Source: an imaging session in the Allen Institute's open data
# Somatostatin cells that favour a change, beside a few that favour a repeat

When one familiar picture replaces another, the somatostatin interneurons in this patch of mouse visual cortex seem at first to respond only a little more. The average cell's response rises by 6%, or by 16% once the mouse's running and licking are allowed for. That average hides a disagreement. Some cells respond up to two-thirds more strongly to the new picture, while a few of their neighbours respond more weakly, one only half as strongly, and need a flash or two to catch up. Each cell keeps its bias for the whole hour. The bias also partly predicts how the cell copes with a skipped flash, and which other cells it fluctuates with. Here a change of scene both raises the total activity of these inhibitory cells and alters which of them carry it.

## The cells and the experiment

Somatostatin (Sst) cells are one of the main inhibitory classes of the cortex. Other work has shown that they collect excitation from many surrounding pyramidal cells and return inhibition mainly to pyramidal dendrites. They are themselves inhibited by interneurons that express vasoactive intestinal peptide (VIP). The excitatory synapses they receive are unusual in starting weak and strengthening with repeated use, so the inhibition they supply tends to arrive late (J Neurosci 2023, PMC10601374, in whisker cortex).

This Allen Institute session followed 20 labelled cells in primary visual cortex, 275 µm deep, around the lower part of layer 2/3. The calcium indicator GCaMP6f reported their activity 31 times a second. Seventeen cells responded broadly to pictures, and population figures refer to them. Two unusual cells are described separately. One more could not be told apart from the glow of the surrounding tissue.

The mouse, a six-month-old male, watched a natural image flash for 250 ms every 750 ms and earned water by licking when the image changed. It had met these eight images in 26 earlier sessions. This was, however, the first session in which flashes were occasionally left out. Five minutes of grey screen came before and after the hour-long task, and ten repeats of a 30-second film ended the session.

The mouse ran for 87% of the task and performed poorly. It detected 70 of 228 changes (31%), licked on 6 of 34 sham changes (18%), and cut short 454 of 721 trials by licking early. After 49 of its 158 misses it licked one flash too late. These are therefore the cells of an active animal that knew the pictures well but reported changes unreliably.

Below, a cell's "settled response" is its response to the same image from the seventh flash of a run onward, allowing for calcium left over from the flash before. A few long pauses and one stretch of unstable imaging are left out of these comparisons.

## 1. Neighbouring cells treat a change in opposite ways

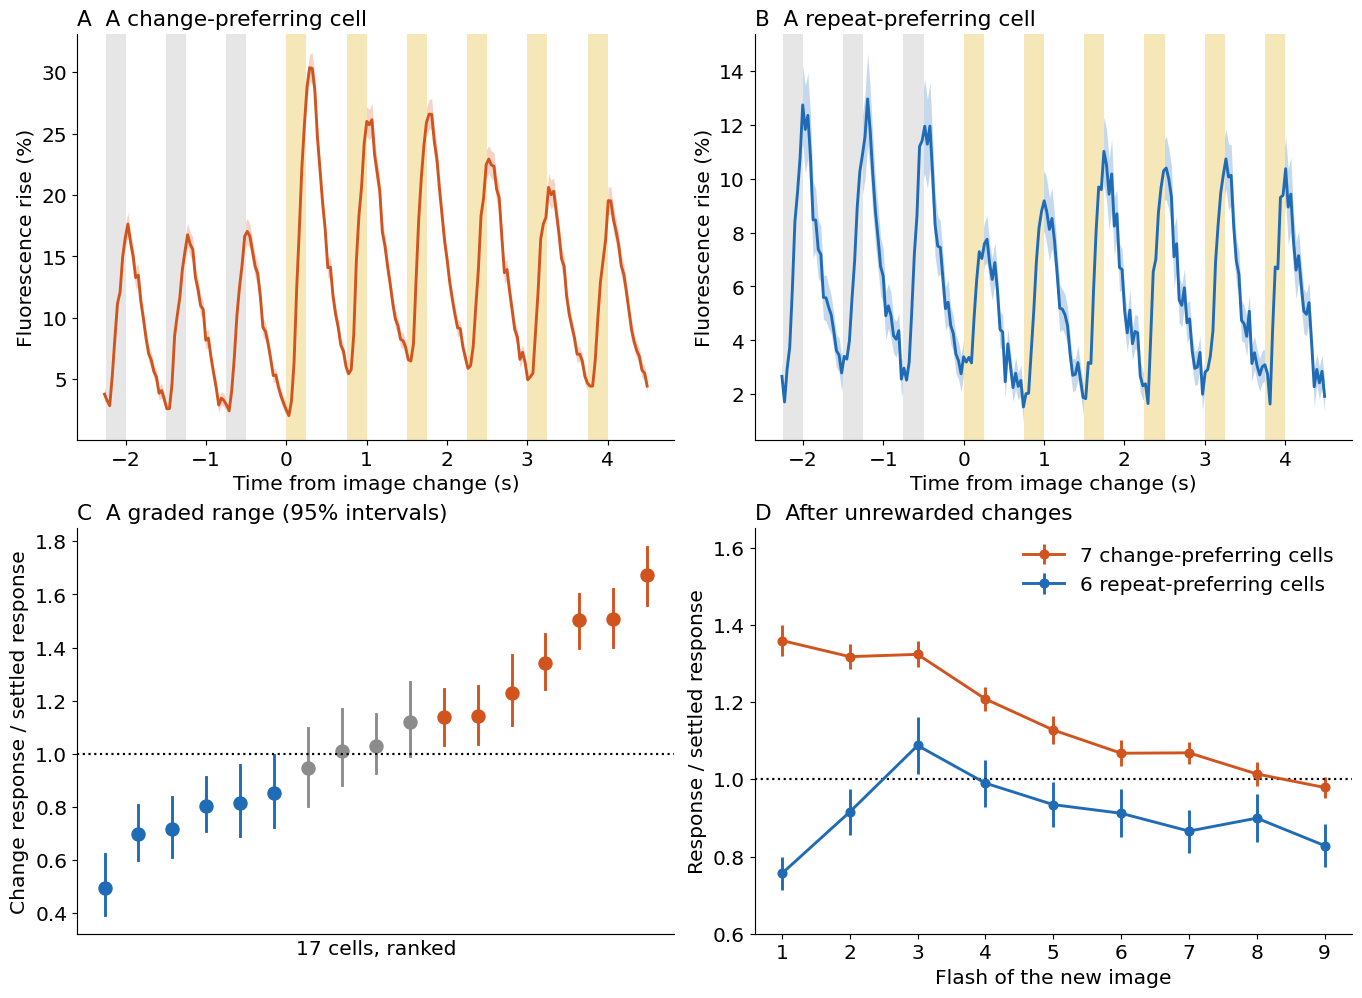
Across 221 changes, the response to a new image ranged from 0.50 to 1.67 times the settled response, depending on the cell (panel C). Seven cells preferred the change, averaging 1.36. Six preferred the repeat, averaging 0.73, although two of these were marginal. Four showed no clear bias. The cells form a graded range, so "change-preferring" and "repeat-preferring" name its two ends and need not be separate types. Panels A and B show the two extreme cells, with the new image's flashes in yellow.

Behaviour accounts for part of the weakening, because the mouse slowed at changes and slowing lowers these cells' responses. Against repeats matched for speed, recent licking and time in the session, the two groups averaged 1.45 and 0.84. The cells kept their order, but ten now clearly favoured the change and only two to four the repeat, depending on how strictly licking was matched.

On balance, then, a change recruits these cells. Their summed fluorescence response rose by 13%, or 23% against matched repeats, and large calcium transients became about 60% more frequent. The response of the surrounding glow, which probably comes mostly from Sst axons and dendrites, rose by 28%. It grew around every cell, so it cannot explain the cells that weakened, and removing it more strictly deepened their deficit.

The two ends run on different clocks (panel D). After unrewarded changes, the change-preferring cells stayed about a third above their settled level for three flashes, then sank to it over the next three to four seconds. The repeat-preferring cells started low, peaked on the third flash and then also declined. They dipped below their settled level, which includes stronger responses late in long runs. The population as a whole was most active 1.5 seconds after the change, at 1.25 times its settled level.

The bias belongs to the cell. The cells' values correlated at 0.96 between alternate changes, at 0.89 between the two halves of the hour, and at 0.82 between two separate sets of four images. Their spread was six times that expected from randomly chosen repeats. The split remained when the mouse was running fast, when it did not lick, and when brain movement and the poorly tracked pupil were taken into account. The repeat-preferring cells also grew about 40% more responsive between the two halves of the hour, against 4% for the change-preferring cells, perhaps partly through a drift in focus. Even compared only with later flashes in the same run, however, the groups stood at 1.33 and 0.79.

Cells that respond to a change and then fade may inherit that behaviour from pyramidal cells adapting to a particular image. Cells that build up may be dominated by facilitating synapses, or may be inhibited at the moment of change. Both are guesses. There is a precedent for the mixture: during sustained high-contrast stimulation, 68% of Sst cells in visual cortex weakened and 32% strengthened (Nat Commun 2022, PMC8873261).

## 2. A skipped flash weakens the next response

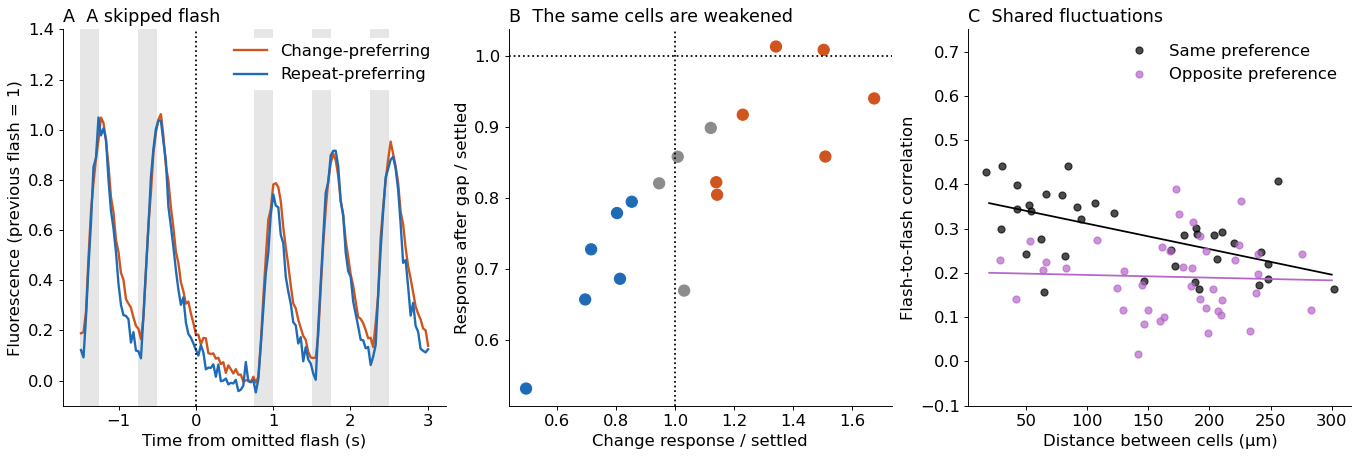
The 193 omitted flashes excited none of the cells. Fluorescence simply kept falling through the gap (panel A), even over the first 20 omissions the mouse had ever seen. The 17 cells produced no large calcium transient during omissions, although they did so on 1 to 20% of ordinary flashes, depending on the cell. VIP cells in the same task do the opposite, ramping up when a familiar image fails to appear (eLife 2020, PMC7043888).

A rest ought to refresh an adapted cell. Yet when the grey interval stretched from 0.5 to 1.25 seconds, the next response fell to 0.81 of its settled size (95% interval 0.74 to 0.88). Most of the loss was gone one flash later. Slower running was not the cause, because the mouse sped up slightly during the gap.

The repeat-preferring cells tended to lose most (panel B). They fell to 0.70, while the change-preferring cells fell to 0.91, a loss small enough to vanish under other ways of measuring the response. A cell's response after a gap tracked its response to a change with a rank correlation of 0.86. With the flash just before the gap as the yardstick, the correlation was 0.66 and the groups were closer, at about 0.75 and 0.85. Their raw peaks, with no allowance for leftover calcium, fell almost equally (panel A).

The cells, and the repeat-preferring ones especially, thus behave as though each flash primes them for the next, and the priming fades within about a second. Lingering synaptic facilitation could do this. So could inhibition from VIP cells that have ramped up during the gap.

The indicator may also contribute, because it responds more steeply when some calcium is already present. Comparing flashes with equal leftover fluorescence shrank the deficit of the repeat-preferring cells, from 27% to about 20% at a change and from 30% to about 16% after a gap. When the outgoing image had driven a cell harder than the incoming one, only three of the six still showed a deficit at the change. Those three make the best case for priming that is specific to an image. In the others, any recent activity may be enough.

## 3. Cells with the same bias fluctuate together

Responses varied from flash to flash even for the same image at the same running speed, and the cells shared part of this variation (panel C above). Correlations averaged 0.27 among change-preferring cells and 0.32 among repeat-preferring cells, but 0.19 between the groups. These values come from settled flashes, well after any change. The link between similar bias and shared fluctuation held after allowing for distance and image preference (p = 0.008 against shuffled cells), although it was slight for distant pairs.

Distance mattered too. Pairs closer than 100 µm correlated at 0.30, and pairs more than 200 µm apart at 0.20. Similarity of image preference fell from 0.32 to 0.10 over the same range. Both gradients survived a stricter removal of the surrounding glow.

The bias itself formed no clear map. Five of the six repeat-preferring cells lay in one part of the field, but overall, nearby cells were no more alike in bias than distant ones (p = 0.34). Two cells only 29 µm apart had change responses of 1.67 and 0.81.

The likely reading is that neighbouring Sst cells draw on overlapping pools of pyramidal cells, and that cells of like bias share some further input. They could belong to different molecular subtypes, which this recording cannot identify.

## 4. The cells need something to look at

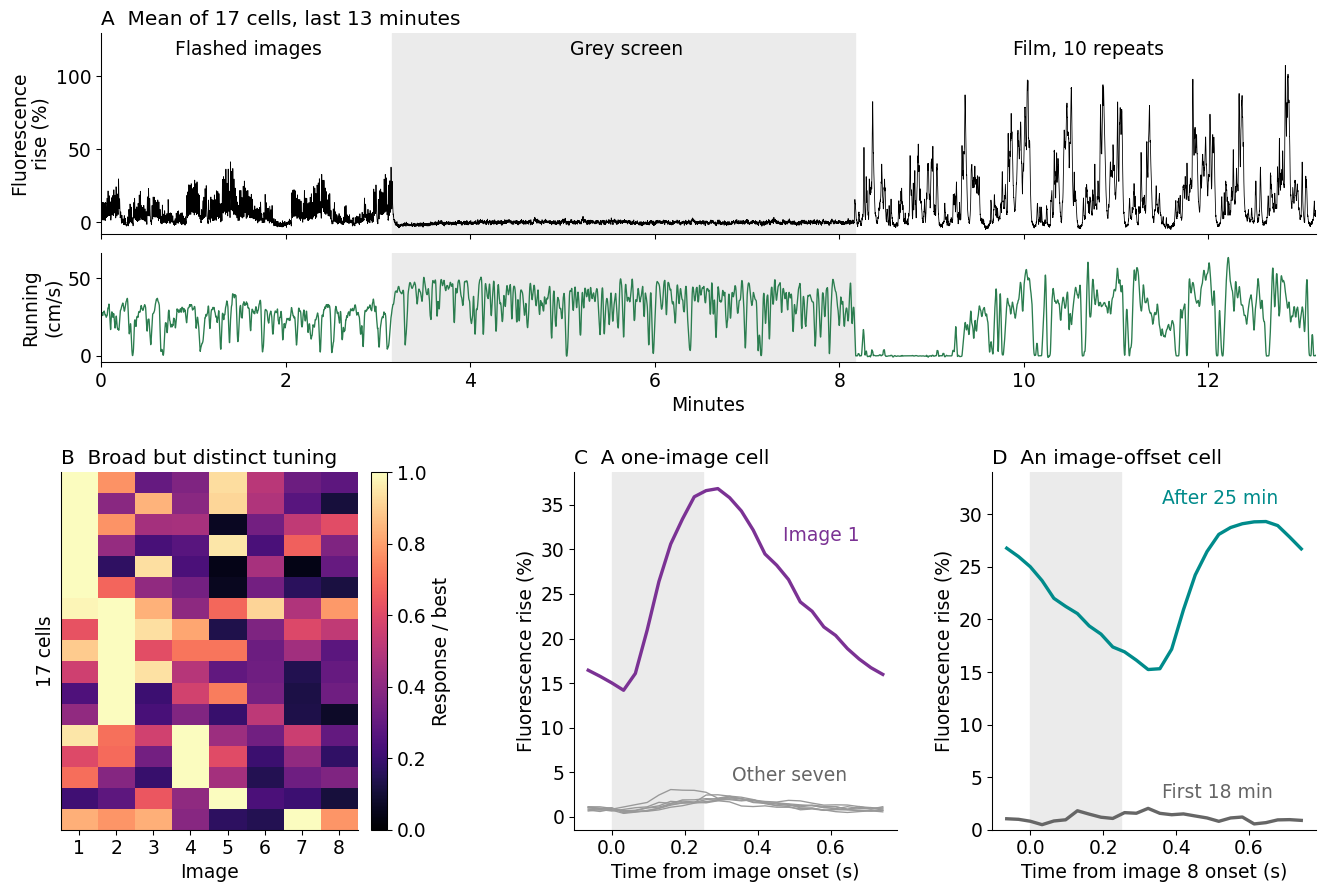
The mouse ran fastest during the grey screen after the task, averaging 35 cm/s, and the cells fell almost silent (panel A). Fourteen of the 17 produced no large transient in nearly five minutes. Twelve were equally quiet before the task, although one cell then produced seven a minute. The median cell produced five a minute during the task and 23 a minute during the film. Other work finds that running raises Sst activity in front of a grey screen (Neuron 2018, PMC5946730). Any such effect was small here, although the mouse rarely stopped and sparse firing could have gone unseen.

The film drove most cells harder than the images did. The median cell's best film moment evoked 2.4 times the peak evoked by its best image, with the moment chosen and measured on different repeats. The mouse ran faster during the film, and calcium piles up during sustained activity. Allowing for either brought the ratio down to about two. Twelve of the 17 cells peaked within the same 3.5-second passage. Sustained, moving input should suit cells with facilitating synapses. The film also differed from the images in content and familiarity, so duration is only one possible cause.

One four-second passage was strikingly unreliable, raising mean fluorescence by anything from 2% to 69% on different repeats. Across the eight repeats with running, its strength followed speed (rank correlation 0.88). That passage was picked out after the fact, and shifts of gaze could also explain it.

## 5. Broad tuning still identifies the picture

Each of the 17 cells responded to all eight images. That held for 125 of the 136 cell and image pairings under the stricter removal of surrounding glow, and no image significantly suppressed any cell. Responses reached half their height 100 to 150 ms after image onset and peaked near 290 ms.

Breadth did not mean indifference (panel B). The median cell responded seven times more to its best image than to its worst, and three or four images drove it above half its maximum. Two images were the favourites of 12 cells. Even so, the pattern across cells identified the image on 86% of held-out single flashes, where chance is 12.5%. Summed activity managed only 22%.

Pooling many selective pyramidal cells, with unequal weights, would produce just such broad but distinct tuning. The inhibition returned to the dendrites therefore probably differs in pattern from one picture to the next.

## 6. Two cells each answer to one picture

Two cells broke these rules. The first responded on 91% of the flashes of one image and on fewer than 0.5% of all other flashes (panel C above). Its response was 24% above baseline for that image and about 2% or less for each of the others.

The second responded when an image disappeared (panel D). Its fluorescence fell while the picture was on and began to rise 100 to 140 ms after it went off. It strongly favoured the image that drove the other cells least. No rise followed when that flash was omitted, so the cell was responding to the offset and was not anticipating the next flash. It was also nearly silent for the first 18 minutes of the task. Its activity after that image averaged 1% above baseline then, and 26% from the 25th minute on. The cell brightened slowly over the session, so a drift in focus may have helped to reveal it, and this should not be read as learning.

Both cells were large and dim, and both largely ignored the film. They may be rare Sst types, or not Sst cells at all. This mouse line is known to label some other neurons, including fast-spiking interneurons (Front Neural Circuits 2013, PMC3857604).

## 7. Behaviour scales the response, but the change signal does not predict the choice

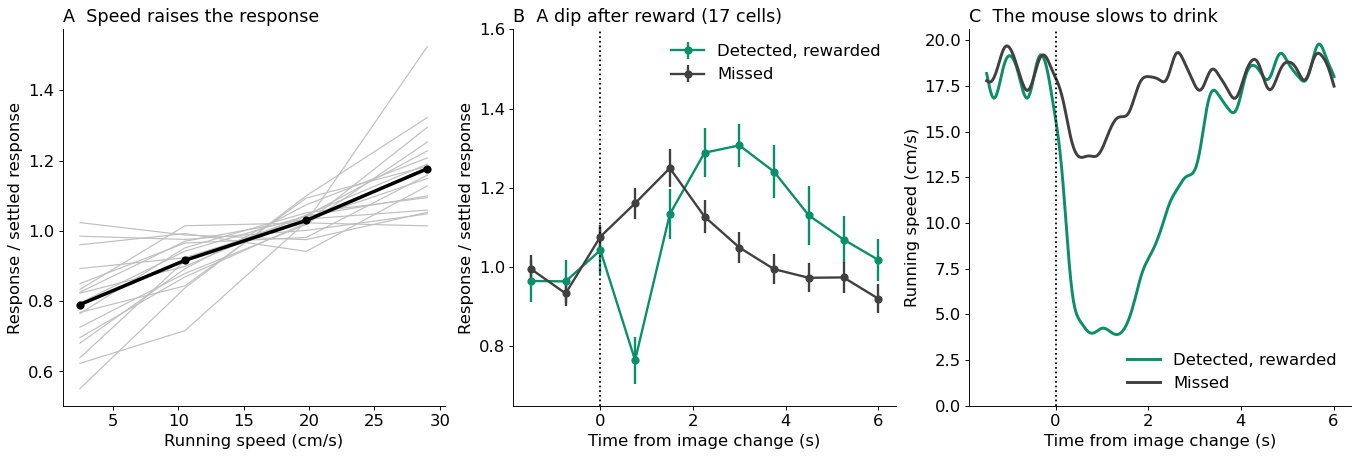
Running evoked little by itself, but it amplified what the images evoked. Responses grew steadily from 0.79 of the settled level below 5 cm/s to 1.18 above 25 cm/s, and all 17 cells moved in that direction (panel A). This agrees with earlier findings that running enhances Sst responses to large stimuli (PMC5946730). It does not fit the simplest disinhibition scheme, in which running silences Sst cells through VIP cells. Extra drive from pyramidal cells may outweigh that inhibition.

During four long pauses, each lasting about one to one and a half minutes, responses dropped to about 0.6. The mouse also narrowed its eye and licked repeatedly at those times, perhaps while grooming, so those pauses are a poor measure of quiet rest.

The pattern across the cells distinguished a change from a repeat well. On a scale where 0.5 is chance and 1 is perfect, it scored 0.86 on held-out flashes, against 0.65 for summed activity. But this signal was just as strong when the mouse missed the change. It separated detections from misses at only 0.49, or 0.51 without the misses that drew a late lick. The mean response was also similar, at 1.04 for detections and 1.08 for misses. Evidence of the change was present in this circuit on many trials when the mouse did not act on it in time.

Detections and misses parted one flash later, while the mouse drank (panel B). The response fell to 0.76 after a reward, compared with 1.16 after a miss, and was lower in all 17 cells. The mouse had also slowed to about 4 cm/s (panel C). Comparing only slow trials narrowed the gap, to 0.76 against 0.93, and below 5 cm/s it nearly closed, at 0.82 against 0.87. Slowing may therefore explain half of the dip or more. A brief reward-related inhibition, perhaps from VIP cells, could account for any remainder. Three seconds after a rewarded change the cells rebounded to 1.31, although most of that excess over missed trials went with recent running and licking. Reward and drinking cannot be separated here.

## What this suggests

In this one mouse, Sst activity depended first on the picture, then on the last few seconds of viewing and on running speed. It carried no positive signal for a missing stimulus and no clear sign of the coming decision. What stands out is that a change strengthened many cells while weakening a few of their neighbours, consistently enough to characterise each cell.

If the two ends of that range inhibit different pyramidal cells or different dendrites, a change of scene would briefly tighten inhibition on many targets and loosen it on a few. That is a guess, since neither the targets nor the VIP cells were recorded. Seventeen cells in one plane also cannot show how common each bias is, or whether it arose through weeks of training.

